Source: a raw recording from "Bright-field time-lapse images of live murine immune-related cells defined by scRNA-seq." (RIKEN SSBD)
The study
The depositors filmed single live mouse cells in bright field, then isolated each with an automated cell picker and profiled it by single-cell RNA sequencing, which gave its type. One set covers three cell lines (T cell, leukemia, hematopoietic progenitor); the other covers primary blood CD4+ T, CD8+ T and B cells.

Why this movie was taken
It is one of many recordings in a collection pairing live-cell images with sequencing-defined types; it was not chosen for a particular event and may be uneventful. The central cell was typed as leukemia line; the three lines were apparently imaged as a mixture (inferred from the file name). Nikon Ti2-E inverted microscope, 20x objective, one focal plane, one greyscale panel. There is no reporter: brightness is optical contrast and depends on focus. 30 frames, 1 min apart, 0 to 29 min. The crop is 32 x 32 um, enlarged 4x from 100 x 100 px (0.08 um per pixel as shown), with fixed contrast and no frames dropped or averaged. It appears re-centred on the cell in each frame (inferred), so travel across the dish cannot be read. Any other cell in view is of unknown type. No treatment or stimulus is recorded; medium, temperature and substrate are unknown.

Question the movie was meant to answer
No specific question is stated for this movie; what do the shape, outline and visible texture of this cell look like over 29 min, and do they change?

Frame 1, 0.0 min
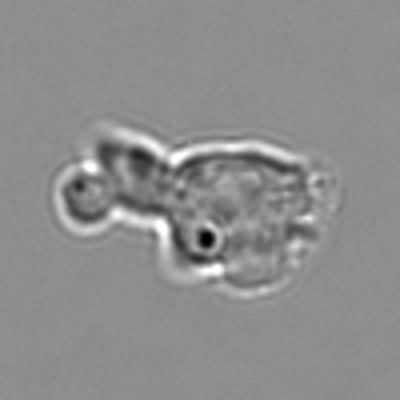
The cell is a mouse leukemia-line cell, and it is already strongly polarised, about 23 µm long rather than round. Leukocytes of this kind typically move by pushing out actin-rich protrusions at the front while myosin II contracts the rear, where a tail called the uropod gathers. Here a broad body, about 11 µm across, carries a thin, uneven fringe of small folds at one end, which fits a ruffling leading edge. At the other end the body narrows abruptly into a thick stalk capped by a rounded knob of 4 to 5 µm, probably a uropod. The knob could instead be a bleb or an attached cell fragment, and one frame cannot settle which end leads.

A smooth, low-contrast bulge on the flank, with little granular texture, looks like a thin lamella or a bleb. The cytoplasm is mottled, with no clear nuclear outline, and holds one compact, strongly refracting inclusion of about 1.5 µm, possibly a lipid droplet or vacuole; focus alone could exaggerate its contrast.

No stimulus is recorded, so the movie tests what this cell does unprompted: whether the polarity persists, whether the fringe and bulge turn over, and whether the knob is retracted or shed. Re-centring removes travel from the cell's place in the view, so movement has to be read against the faint fixed texture of the background.

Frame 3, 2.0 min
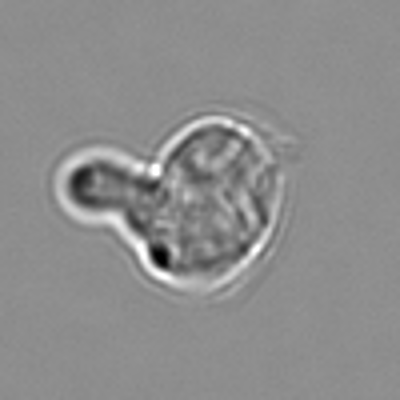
The cell is crawling toward its broad end: against the fixed background texture, the knobbed tail moves about 6 µm toward the body in two minutes, so it is being pulled along as a rear. In the first minute the front also advances 3 to 4 µm while its fringe gives way to a narrow pointed tip and a thin granular veil replaces the smooth flank bulge. By 2 min both are gone and the edge has slipped back 1 to 2 µm, leaving a broad, rounded margin with only faint wisps outside it, possibly retraction fibres. The cell therefore shortens from about 23 to 19 µm mainly because its rear catches up. Probably myosin contraction draws in the rear as the front's branched actin disassembles; altered adhesion or a tilt could contribute.

The knob and stalk merge into one smooth, blunt finger, which shows cytoplasmic continuity and makes a separate attached fragment unlikely. Together with its trailing movement, this favours a uropod. The dense inclusion shifts to the cell margin near the stalk's base, perhaps carried by this rearrangement of cytoplasm.

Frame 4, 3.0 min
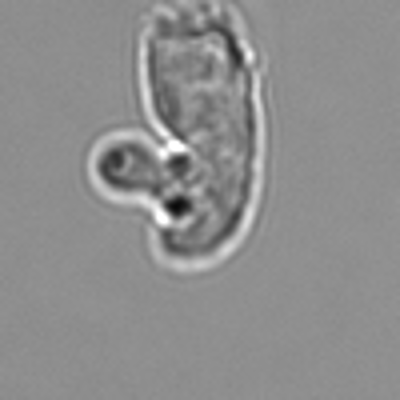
The cell has built a new front roughly at right angles to its old axis, so the rounding at 2 min was a brief pause between protrusions. The new front reaches at least 8 µm beyond the old outline, and the body now stretches into a column at least 20 µm long and about 8 to 9 µm wide. A ruffled fringe has returned at one end, reaching the frame edge, while the opposite end is smooth and rounded. Probably new branched actin assembled at this site while cortical myosin squeezed the sides and pushed cytoplasm forward.

The finger has not followed the new axis: it has moved only about 2 µm and now sticks out from the flank, shorter and rounder, with deep clefts on either side of its neck. It is probably an old tail lagging behind a turn, although a persistent bleb-like lobe is possible; it has not visibly detached. The dense inclusion stays by its base, now beside a fainter rounded body, suggesting organelles gather near the neck, although focus could have revealed the second one.

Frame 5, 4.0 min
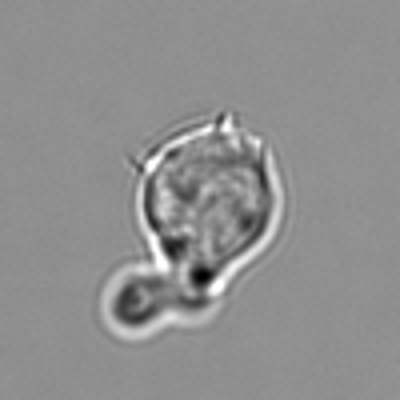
The cell has crawled into the front it made at 3 min: within a minute the leading edge advances about 10 µm along that direction and the tail follows by nearly as much, against the fixed background texture. Most of the cell now lies ahead of where it stood. The column has shortened into a compact body about 11 to 12 µm wide because the rear caught up, not because the front was pulled back. The long fringe has nevertheless shrunk to a smooth arc bearing two small spikes and a few folds to one side; the spikes could be retraction fibres or short filopodia. Probably ruffling actin has disassembled after a fast burst of protrusion, while myosin drew in the rear.

The body tapers to a waist of 4 to 5 µm. Beyond it lies a bent, two-lobed tail, still continuous with the body and opposite the spiky edge. The smaller lobe may be what remains of the column's rounded end, emptied as myosin squeezed cytoplasm forward, or the finger may simply have bent.

A tail that swings in behind a new direction of travel is what a uropod does. Both dense inclusions remain at the neck, so they are probably organelles held near the tail base rather than drifting freely.

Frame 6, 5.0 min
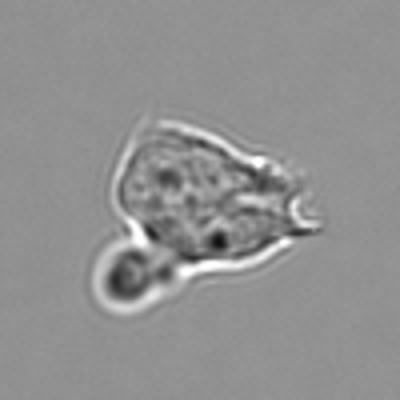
The cell is repolarising again: within a minute the compact body stretches into a wedge about 16 µm long, extending a tapered, ragged end from near the side that carried folds at 4 min. This tip has small ruffles, a concave notch between two points, and a groove running back into the cell, probably a membrane fold. It reaches about 4 µm beyond the earlier outline, so it is a protrusion, probably built by renewed actin assembly at surviving folds; the notched edge suggests membrane pulled taut between two advancing or attached points. The opposite edge has lost its two spikes and hardly moves.

The tail advances about 4 µm along the cell's previous heading, and shortens from two lobes to one rounded knob of about 4 µm on a short neck, so its smaller lobe was probably drawn into the body. The knob itself persists, roughly opposite the new tip.

The densest inclusion now lies about 4 to 5 µm from the neck, which weakens my suggestion that it is held at the tail base; cytoplasmic flow or reshaping could have moved it.

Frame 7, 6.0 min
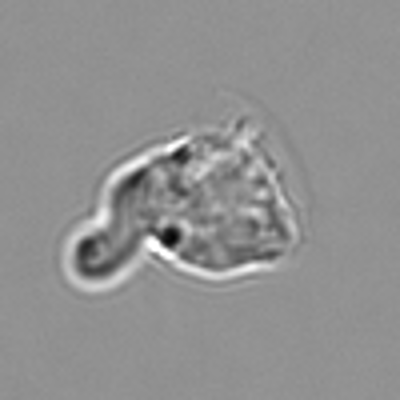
The cell spreads its ragged tip into a broad front opposite the tail, but widens rather than advances. The notch between the two points has filled in, and the edge is now about 11 µm across, with small folds at one corner, while its thick margin stays where the tip was. A faint arc 2 to 3 µm beyond it is probably a very thin lamella, although some of it could be an optical fringe. Spreading like this fits branched actin pushing along the whole edge.

The rear is narrowing: the rounded shoulder beside the knob now tapers into the tail, and the sharp neck has become a smooth, curved stalk. The tail lies about 2 µm farther back than at 5 min, so the stalk has been stretched; it is not yet being pulled in toward the front. Contraction around the stalk could still have squeezed its cytoplasm forward.

The densest inclusion again lies beside the tail base, about 2 µm from the cleft, so it may be loosely retained there, with excursions, rather than fixed.

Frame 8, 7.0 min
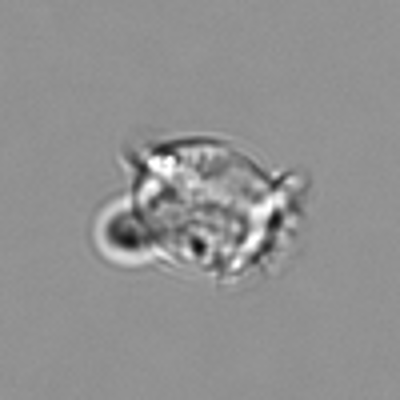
The cell is retreating from the side it had spread into: in one minute the front edge falls back 5 to 6 µm and the tail also moves back about 3 µm, against the fixed background texture. The thin spreading edge of 6 min has folded into a thick ruffled band with short spikes, and the faint arc beyond it is gone. In fibroblasts, lamellipodia can lift rearward during ruffling (PMC7239657). Probably the lamella here failed to hold its grip and the cell recoiled toward its rear.

The cell shortens from about 20 to 17 µm as the body slides back against the tail, so the curved stalk disappears and a round knob of about 4 µm sits directly on the body. The stalk's cytoplasm was probably taken into the body, although a tilt could hide it. A small pointed fringe also appears on the shoulder beside the knob. It could be a competing protrusion, or membrane wrinkled by retraction.

The body's margin has changed contrast while the knob keeps its halo, suggesting altered body height or focus, so internal textures are hard to compare. The inclusion lies 3 to 4 µm from the neck, again only loosely retained.

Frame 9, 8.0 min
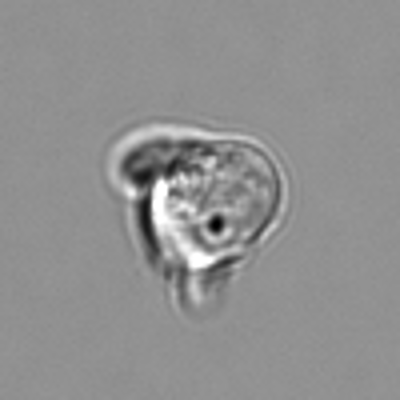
The cell has abandoned the front it held from 5 to 7 min and moves off toward another side. Its ruffled band and short spikes are gone, leaving a smooth, rounded margin on a compact body about 10 µm across, so that side lasted only about three minutes. The body shifts another 6 to 7 µm against the background texture, mainly toward a faint, smooth flap about 4 µm long that extends roughly at right angles to the old axis. The flap therefore leads the movement and is probably a brief lamella or bleb, rather than membrane left behind by retraction.

The flank between flap and tail bears a strongly contrasted dark and bright band. This is probably a margin raised or folded out of focus, which fits a body rounding up under cortical tension and losing adhesion there.

The tail is now a broad, hooked lobe on the shoulder that bore the pointed fringe, only 2 to 3 µm from its last place. The knob may have broadened there, or been absorbed while that shoulder bulged. A rigid turn fits poorly, because the inclusion did not turn with the tail. It now lies about 6 µm from the lobe's base, further weakening retention there; its sharper contrast may be focus.

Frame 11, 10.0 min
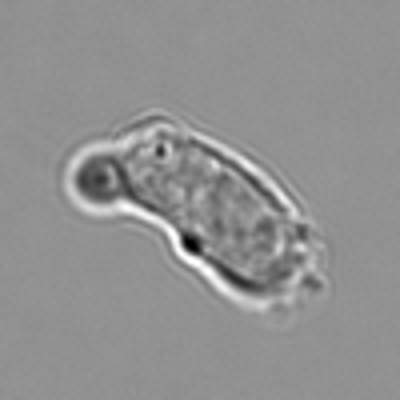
The cell has rebuilt a front opposite its tail and is now crawling fast behind it. Protrusion comes first: at 9 min the formerly smooth side draws out about 5 µm into a pointed, folded tip while the tail stays within 1 µm of its place. In the next minute the leading end advances about 12 µm and the tail follows by about 9 µm, as the tip broadens into a ruffled fringe with small lobes and the cell stretches to about 22 µm long and 8 µm wide. Probably branched actin restarted at the tip and spread along the edge, while myosin tension narrowed the flanks and pulled up the rear.

The flap from 8 min did not become the front. By 9 min only a remnant and a thin rim along that flank remain, and by 10 min the flank is a concave, sharply bounded edge, which fits a failed or retracting protrusion.

The hooked lobe has resolved into a round knob of about 4 µm on a neck, so the tail was reshaped at 8 min, not absorbed. A very faint line now trails from it back along the path just travelled, as a retraction fibre would, which strongly favours a uropod.

The dense inclusion now lies against the concave flank, about 7 µm from the neck, further evidence against retention at the tail.

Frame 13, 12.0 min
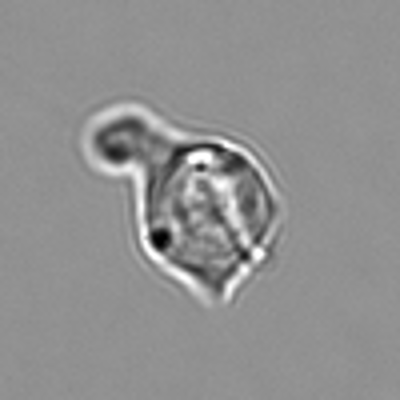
The cell keeps crawling for one more minute, then stops and withdraws its front. By 11 min it has advanced another 7 µm, tail included, while its lobed ruffles flatten into a faint, thin veil and it remains about 23 µm long. Faint lines stretch from the tail directly opposite to this movement, probably retraction fibres left on the substrate. By 12 min the tail has not moved further, the veil is gone, and the front edge has slipped back about 2 µm, leaving a compact body about 11 by 13 µm. The front side is now angular, with nearly straight edges meeting at a pointed tip and a sharp corner. This fits actin disassembly and cortical contraction, with membrane pulled taut between a few remaining attachment points, although the tip could instead be starting a new protrusion.

A straight band that sharpens across the body is probably a fold in the gathered surface; stronger internal contrast may mean a taller cell or a focus change.

The tail has become a bent lobe on a short, broad neck, still joined to the body, so its shape changes while its identity lasts. The dense inclusion stays along the same flank, 5 to 7 µm from the neck, so it moves less than the front does.

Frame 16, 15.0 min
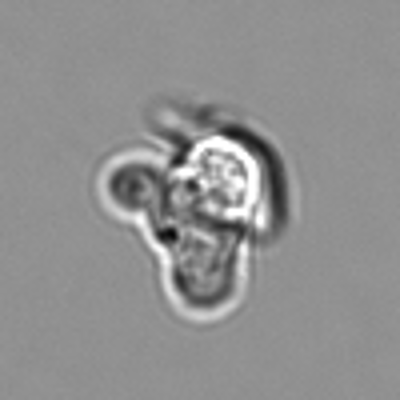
The cell rebuilds a broad front opposite its tail without moving off, then loses it as that region lifts or folds. At 13 min a thin granular veil emerges near the angular corner of a rounded body, and by 14 min it has become a ruffled edge about 16 µm long with short spikes. This favours a new protrusion at that corner over the taut, retracting membrane I preferred at 12 min. The tail stays within about 1 µm throughout, so this front spreads sideways but does not pull the cell along. Vesicle-like bodies are easier to see at 14 min, probably because spreading has flattened the cell.

Within the next minute the ruffles are gone. A groove now divides the body into a sharp, smooth lobe about 6 µm wide and a domed region with a blurred margin and strong halo. The dome's outer margin remains within 1 to 2 µm of where the ruffled edge stood, so the front has risen roughly in place rather than being dragged back. The dome is probably cell body lifted out of focus as adhesion failed and cortex contracted, although a second cell lying over it cannot be excluded. Nothing here establishes division.

The tail remains a round 4 to 5 µm knob, but shifts about 5 µm along the flank in the last minute. The dense inclusion stays on the same flank, so both outlast this front too.

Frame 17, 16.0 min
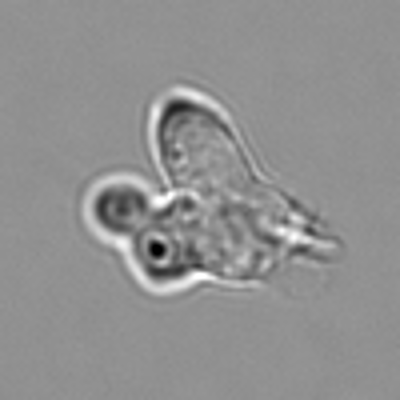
The cell reverses the folding contraction within a minute and flattens into a lobed body about 20 µm long. The blurred dome is gone. In its place a smooth, finely granular lobe 6 to 7 µm wide lies in focus, reaches about 4 µm beyond the dome's margin, and runs without a boundary into the body. This favours raised cell body settling back onto the substrate over a second cell lying across it, though a neighbour that left between frames cannot be strictly excluded.

The lobe that was sharp at 15 min has drawn back about 5 µm to a low bulge beside the inclusion. Its cytoplasm was probably squeezed back into the body as pressure and cortical tension redistributed.

Opposite the tail, the cell extends a tapered tip by about 6 µm, with several spikes and a very faint veil alongside, which fits renewed actin assembly. The side lobe and the spiked tip are thus two protrusions pointing different ways. The round 4 µm knob keeps its size and moves only about 2 µm, and the dense inclusion stays next to its neck. The sharp ring around the inclusion probably reflects focus, not growth.

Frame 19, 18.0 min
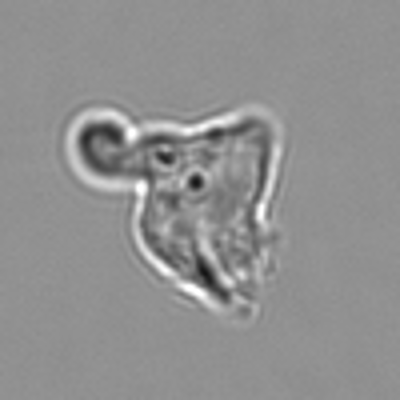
The cell shifts bodily toward its side lobe, then turns sharply back. Between 16 and 17 min the tail moves about 6 µm and the visible body about 7 µm to that side, against the background texture. The side lobe therefore disappears because the body moves into it, while the spiked tip of 16 min is abandoned. The cell is now one tapered wedge, at least 19 µm long, widening from the tail toward a granular end with fine spikes along one side. The true front lies beyond the frame, so its shape and full length are unknown.

By 18 min the body is broad and compact again. The corner opposite the tail is smooth, while ruffles and a folded tip have pushed out about 8 µm obliquely, on the side away from the former lobe; the tail has moved only about 2 µm. The dark, straight band there is probably a membrane fold. Protrusion into newly covered ground makes this a new front rather than a retracting attachment, probably driven by actin assembly.

The tail broadens into a finger at 17 min, then regains a hooked knob and neck, again outlasting the front. Two dense inclusions now lie in the body, the round one about 4 µm from the neck.

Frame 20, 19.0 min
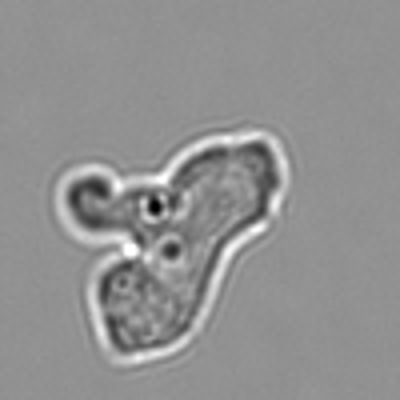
The cell has crawled toward its ruffled side and split its front into two smooth lobes, so it now has three arms with the tail as the third. Within a minute the whole cell, tail included, moves 7 to 8 µm in the direction the ruffles faced at 18 min, so that front did pull it forward. The ruffles, folded tip and dark band are gone. The corner opposite the tail has rounded into one lobe and the formerly ruffled side into a broader, granular one, each 6 to 8 µm wide and together spanning about 21 µm. Probably front actin disassembled while cortical tension squeezed the middle, driving cytoplasm into two weaker regions. The smooth edges suggest pressure-driven bulging more than ruffling, but two competing fronts are possible.

The middle is still 6 to 7 µm wide and continuous with both lobes. Given the cell's earlier reversible folding, this pinching is not evidence of division.

The tail keeps its hooked knob. A sharp cleft now separates it from the broader lobe, and both dense inclusions stay at the junction of the three arms while cytoplasm redistributes around them.

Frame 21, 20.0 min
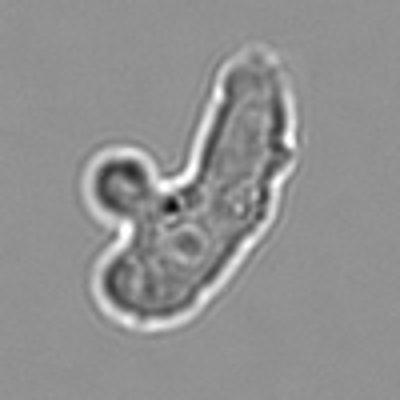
The cell is resolving its two-way split by putting its cytoplasm into one arm. The lobe that lay opposite the tail lengthens and swings into a column 5 to 7 µm wide, making the cell about 24 µm long. The broader, granular lobe shrinks to a smooth, rounded end. A faint, thin cap at the column's tip fits new actin-rich membrane, so protrusion has probably resumed there while cortical tension squeezed cytoplasm out of the losing lobe. A small pointed fold on the column's outer flank may be leftover membrane from the bend.

The middle has widened from 6 to 7 µm to about 10 µm, which supports reading the earlier pinch as reversible reshaping, not division.

The tail rounds up to a 4 µm knob on a shorter neck, but it now sits on the flank, as at 3 min: this front is oblique to it, so tail position alone does not set where the cell protrudes. The densest inclusion lies in the angle between tail and column; the second looks paler and ringed, probably from a focus change.

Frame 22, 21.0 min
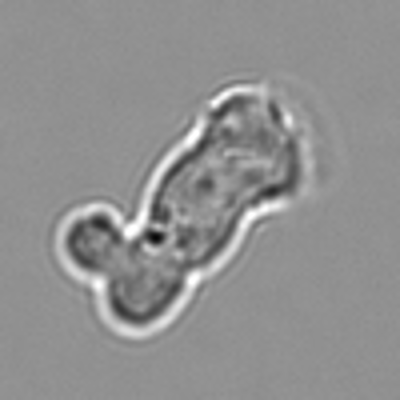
The cell is completing the choice it began at 20 min: it is spreading the winning column into a broad front and gathering the losing lobe beside the tail. The column widens from 5 to 7 µm to about 7 to 10 µm, and the bent body straightens. A very faint arc now lies 2 to 4 µm beyond the front edge, probably a thin lamella built by branched actin, although part of it could be an optical fringe.

Behind this, the losing lobe shrinks to a smooth, sparsely textured knob about 6 µm wide. A new notch on the outer flank faces the tail's cleft and leaves a waist of about 6 µm. Cortical myosin probably tightened here and pushed cytoplasm and organelles forward. The resulting two-lobed rear resembles 4 min, which supports the idea that an emptied arm formed the extra lobe then.

The tail stays round, and the densest inclusion lies at the waist. The ringed body can no longer be identified, so its movement and focus cannot be separated.

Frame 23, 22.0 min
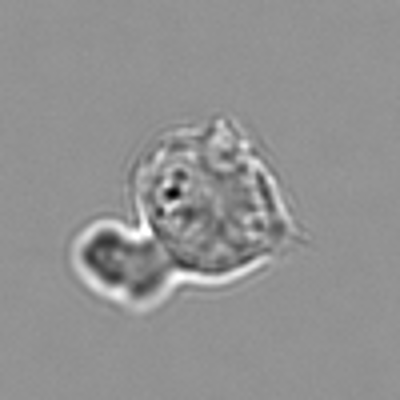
The cell pulls its rear up into the front it spread at 21 min, shortening from about 23 to 18 µm. Against the fixed background texture, the thick front margin holds its ground or gains about 1 µm while the tail advances about 5 µm, so this compaction is rear retraction, not collapse of the front. It gathers the cytoplasm into a body about 12 µm across. Only the faint arc beyond the edge is gone; in its place is a nearly straight margin between a small folded peak and a corner bearing fine spikes, probably held by attachments or by surviving actin while myosin contracts behind it. The arm that won at 20 to 21 min has therefore carried the whole cell in its direction.

The losing lobe has shrunk and merged with the tail into one bent, two-lobed rear about 7 µm long, on a neck of about 4 µm. This directly supports the 4 min idea that an emptied arm can form the extra tail lobe.

The body now looks sharply granular with a thin rim along the flank above the neck, while the tail is blurred, so the tail may be lifted off the substrate; a focus shift could contribute. The densest inclusion, with two smaller dark bodies beside it, lies about 4 µm from the neck.

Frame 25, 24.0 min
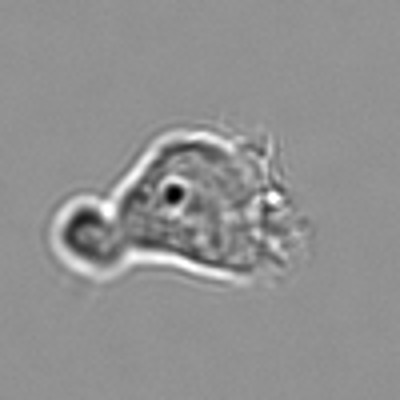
The cell extends its front opposite the tail again, stretching from about 18 to 21 µm. At 23 min a thin veil, about 5 µm deep, spreads from near the corner that bore fine spikes and carries the edge about 3 µm forward. A sharp ridge separates it from the thicker, granular body, probably marking where an actin-rich lamella that excludes most organelles meets the cell body, although a membrane fold is possible.

By 24 min the smooth veil and ridge have given way to a ruffled, spiky band about 12 µm across, and the edge makes no further advance. This repeats the veil-to-ruffle sequence of 6 to 7 and 13 to 14 min, and again suggests actin assembly with poor adhesion.

The rear reorganises in step: the tail moves about 3 µm forward, its extra lobe is drawn in, leaving a 4 to 5 µm knob, and the rounded shoulder becomes a slope, as expected if rear contraction pushes cytoplasm forward. A short, faint streak behind the knob is probably a retraction fibre. The dense inclusion stays about 5 µm from the neck; its rounder, ringed look is probably focus.

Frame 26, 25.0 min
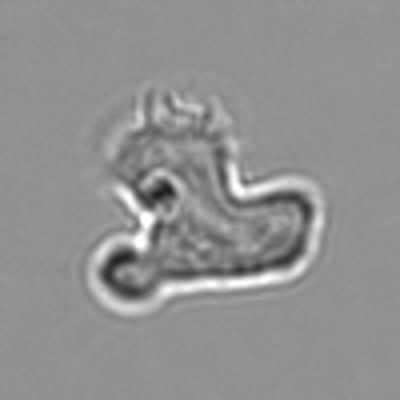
The cell has switched its front again, pushing out a new arm at about a right angle to the tail-to-front axis it held at 24 min. The arm rises from the flank that had become a slope and reaches about 5 µm beyond the old outline. It is 8 to 10 µm wide and ends in folds and spikes, with a faint rim beyond one side that may be thin lamella or partly an optical fringe. Probably branched actin assembled here, perhaps spreading from the spiky corner nearest this flank.

The former front has lost its spikes and become a smooth, rounded lobe 7 to 8 µm wide, which fits actin disassembly and a tensed cortex. Its outer end stays within 1 to 2 µm of where it was, so the old ruffled band did not swing round to become the arm; a second front formed beside the first. The lobe is still thick and granular, so its cytoplasm has not yet drained into the new arm.

The tail remains a round knob of about 5 µm, now oblique to the front as at 3 and 20 min; it has moved 2 to 3 µm along its former heading. The dense inclusion stays about 5 µm from the neck, beside the new cleft between tail and arm; its irregular, partly ringed look could be focus or an overlapping second body.

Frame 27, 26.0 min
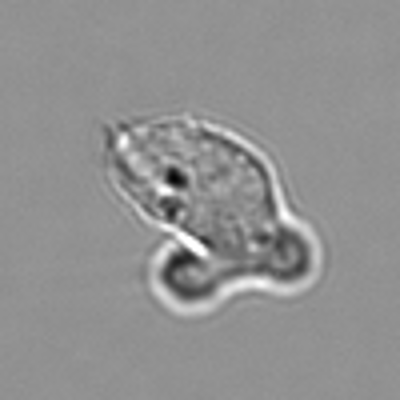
The cell finishes the front switch it began at 25 min: its rear retracts into the new arm as the old front empties. The tail moves about 6 µm, whereas the arm's edge and the outer end of the former front each stay within about 2 µm, so the arm has not swung; the cell has contracted from behind between two held ends. The former front, a thick granular lobe 7 to 8 µm wide, shrinks to a smooth knob of about 5 µm, and the arm fills into a broad oval body about 10 µm across. Cortical tension probably tightened around the losing lobe and squeezed its cytoplasm across.

The winning arm has already lost most of its folds and spikes. Its margin is now a smooth, thin rim, and small folds and points survive only at the tip farthest from the tail, so actin-driven protrusion has probably narrowed to that spot, unless these are retraction remnants.

The tail keeps its 4 to 5 µm knob beside the emptied lobe, repeating the two-lobed rear of 21 to 22 min. Two dense bodies are now separate, about 2.5 µm apart, which favours an overlapping second body over focus alone at 25 min. The darker one lies about 7 µm from the neck, so it probably moved forward with the cytoplasm.

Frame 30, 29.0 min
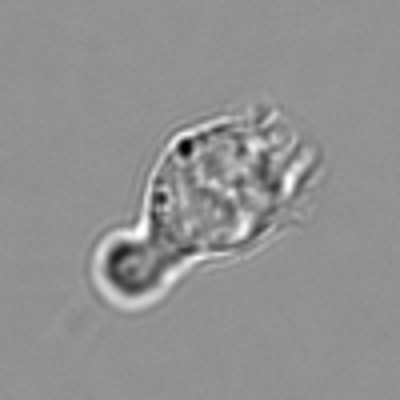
The cell absorbs its emptied lobe and reshapes its front repeatedly over three minutes without crawling away: the tail stays within about 2 µm of its place. At 27 min the lobe shrinks to a blunt shoulder while a thin, granular edge and a faint veil spread around the body's far end. Protrusion therefore had not lastingly narrowed to one spot, as I proposed at 26 min. By 28 min that end is a pointed ridge, and a smooth, clear lobe about 5 µm long bulges from the flank beside the tail. This is probably a thin lamella or a bleb; either way, it is gone by 29 min. The front is then a folded, spiky band opposite the tail, making the cell about 21 µm long, probably through renewed actin assembly with poor adhesion.

The tail remains a 4 to 5 µm knob. Faint streaks run from it back toward ground the cell has left, clearest at 28 and 29 min. They are probably retraction fibres, which trail behind migrating cells (PMC9786993), and they support a trailing uropod that may be held by them while the front wanders. The dense inclusion now hugs the flank about 8 µm from the neck. Over 29 min, individual fronts last only minutes while the tail persists and follows the cell.

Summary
This leukemia-line cell crawls with a lasting tail and a front that it repeatedly replaces, with no recorded stimulus. Probably branched actin builds each protrusion, while cortical myosin pulls up the rear and shifts cytoplasm between lobes; neither molecule is labelled. Read against the faint fixed background texture, the tail ends about 43 µm from its start, and the body averages about 4 µm per minute. Movement comes in bursts. A front made at right angles at 3 min carries the cell about 10 µm by 4 min. A broad front then fails, and the cell falls back from 6 to 8 min. A new tip at 9 min leads a 16 µm run by 11 min, followed by a halt until 14 min. At 15 min part of the body becomes a blurred dome, probably lifted, and flattens by 16 min. The cell turns sharply between 16 and 19 min, when two lobes compete. One wins by 21 min, and the rear is pulled into it by 22 min. Another arm wins at 25 to 26 min. From 26 to 29 min the tail is nearly still while the front reshapes. Throughout, the tail stays attached, usually as a 4 to 5 µm knob.

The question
The movie answers clearly that shape and outline change, often within a minute: compare 0, 6, 15, 21 and 29 min. The cell alternates between elongation, to about 20 to 25 µm, and compaction, which often means the rear catching up rather than the front collapsing (0 to 2, 3 to 4 and 21 to 22 min). It typically has a granular body, a veiled, ruffled or smooth front and a rounded tail. The answer on texture is only partial. A dense inclusion remains recognisable but shuttles between the neck (6, 16 and 20 min) and a forward flank (10 and 29 min); near 18 min a second body makes its identity less certain. A single focal plane cannot separate internal change from height or focus. Travel is inferred on the assumption that the background texture is fixed to the dish; if it lies in the optics, stage movement would be included. Neither molecular mechanism nor division is established, and one cell cannot define the leukemia type.

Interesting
1. The tail outlasts many fronts, follows the cell and trails faint lines along paths it has left (10 to 15 and 24 to 29 min), but fronts can form obliquely to it (3, 20 and 25 min). This could mean a stable rear with loosely coupled front selection; in neutrophil-like HL60 cells, a strong myosin II rear resists repolarisation (PMC8595366). Confidence: high for persistence and trailing, moderate to high for a uropod. Test: label myosin II, ezrin and actin, and track uncropped cells.

2. Losing lobes empty as another arm grows, then merge into the rear or body (20 to 22 and 25 to 27 min), while the rear retracts about 5 to 6 µm toward held front edges. Rear contraction and cortical tension may settle competition between fronts. Confidence: high for the sequence, low for the cause. Test: image volume in 3D with a cytoplasmic dye, and inhibit myosin II or ROCK.

3. Thin veils become ruffles within about a minute (6 to 7, 13 to 14 and 23 to 24 min), and the cell then retreats or stalls, whereas other fronts carry it 7 to 10 µm in a minute. Poor adhesion could separate failed from productive fronts and explain the lifting at 15 min. Confidence: moderate for the sequence, low for adhesion. Test: compare integrin-ligand with non-adhesive coatings, using interference reflection or TIRF imaging.

